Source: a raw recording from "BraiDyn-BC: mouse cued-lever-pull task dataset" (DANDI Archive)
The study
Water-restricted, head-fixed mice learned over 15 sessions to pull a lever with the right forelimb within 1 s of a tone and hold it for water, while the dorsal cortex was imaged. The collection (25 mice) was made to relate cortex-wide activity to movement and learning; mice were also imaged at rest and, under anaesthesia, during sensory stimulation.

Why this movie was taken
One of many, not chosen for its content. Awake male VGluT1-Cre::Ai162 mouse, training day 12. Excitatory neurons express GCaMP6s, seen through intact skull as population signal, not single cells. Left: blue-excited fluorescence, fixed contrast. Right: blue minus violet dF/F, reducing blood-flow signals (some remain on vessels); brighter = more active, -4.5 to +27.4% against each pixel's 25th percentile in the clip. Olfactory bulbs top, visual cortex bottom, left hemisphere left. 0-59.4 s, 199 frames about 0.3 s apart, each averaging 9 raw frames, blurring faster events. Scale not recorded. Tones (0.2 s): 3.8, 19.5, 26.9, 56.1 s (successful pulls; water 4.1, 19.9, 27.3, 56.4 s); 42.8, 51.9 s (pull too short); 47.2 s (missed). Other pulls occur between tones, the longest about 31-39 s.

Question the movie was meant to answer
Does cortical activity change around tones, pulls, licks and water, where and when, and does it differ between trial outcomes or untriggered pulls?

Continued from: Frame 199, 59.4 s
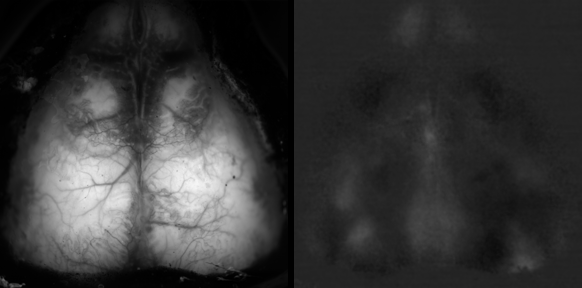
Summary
In this awake mouse, excitatory populations across the dorsal cortex moved between a few recurring states, in the bulk GCaMP6s signal. Anterolateral motor and lateral somatosensory cortex rose on both sides around the rewarded pulls (4.2-4.5, 19.8-20.4, 27.6 and 56.7 s). Motor cortex then faded, even while the lever was still pulled (28.2-29.7, 57.6-59.4 s), whereas the medial somatosensory patches, probably hindlimb or trunk cortex, and the olfactory bulbs stayed active longer (6.6-7.2, 21.0, 28.5, 57.6 s). The short pulls closed similarly (44.1-45.0, 52.5-54.0 s). Pull, licking and sensory feedback from body and face probably drive this sequence together.

Between trials, cortex swung from near-global activation (10.2 s, with an untriggered pull; 41.1 s, with no recorded pull or lick) to troughs (12.6, 35.4, 45.3 s), visual surges (3.3, 15.0, 23.7, 31.5, 54.6 s) and midline retrosplenial-frontal activity (17.4 s), probably reflecting arousal, small movements and internal dynamics. The missed tone was followed by a midline-visual state (48.0-48.6 s). By 59.4 s cortex was mostly quiet, with weak retrosplenial and posterior activity.

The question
Partly. Cortical activity does change around pulls: motor and somatosensory cortex rise bilaterally within about a second of the tone, then activity shifts to medial somatosensory cortex (4.2-7.2, 19.8-21.9, 27.6-29.1, 56.7-58.5 s). No distinct tone response was seen, and pull, licking and water follow each other within about 0.3 s, too close to separate with slow GCaMP6s. Short pulls resembled successes without water (44.1, 52.5 s), so reward is not required. Untriggered pulls without lick contacts also raised motor cortex on both sides (10.2, 13.5 s), so neither tone nor detected licking is required. The miss lacked the pull-like pattern (47.4-48.6 s). The long untriggered pulling cycled through several states, including a near-global trough mid-pull (35.4 s), so motor elevation is not needed to hold the lever. Motor cortex also rose with no recorded pull or lick and little body movement (50.4, 51.6 s). Motor engagement before the tone preceded two successes (3.8, 56.1 s) and one short pull (51.9 s), but not the other successes, the first short pull or the miss, so it does not track outcome. With four successes, two short pulls and one miss, outcome effects remain unproven.

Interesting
1. The olfactory bulbs often stayed active as cortex fell, including without water (11.1, 45.0, 54.0 s). They are not independent of it: they follow the medial somatosensory patches by about 0.3-0.6 s, and by up to about 0.6 s in three other recordings, two of them at rest. Movement-linked sniffing could explain the delay. Confidence is high for the lag and moderate to low for sniffing, since blood flow could contribute. Test with a nasal respiration sensor, odour-free air and a calcium-independent fluorophore control.

2. Visual cortex surged without a known visual cue, often more on the right (3.3, 15.0, 31.5, 48.6 s) but nearly symmetrically at 23.7 and 54.6 s. Head shift is far too small to explain it, and similar surges occur in this mouse at rest before training. Eye movements, which excite visual cortex even with the retinas silenced [PMC9534749], arousal or stray light reaching the left eye could be the cause. Confidence is high for the surges and low for the cause. Test with pupil and eye tracking, darkness and shielding of each eye.

3. The medial somatosensory patches outlast motor cortex after pulls, both rewarded and untriggered (11.1 s). Postural recovery may engage hindlimb or trunk cortex. Confidence is high for the order and low for the cause. Test by mapping body parts in the same mouse, filming posture and perturbing the hindlimb support.

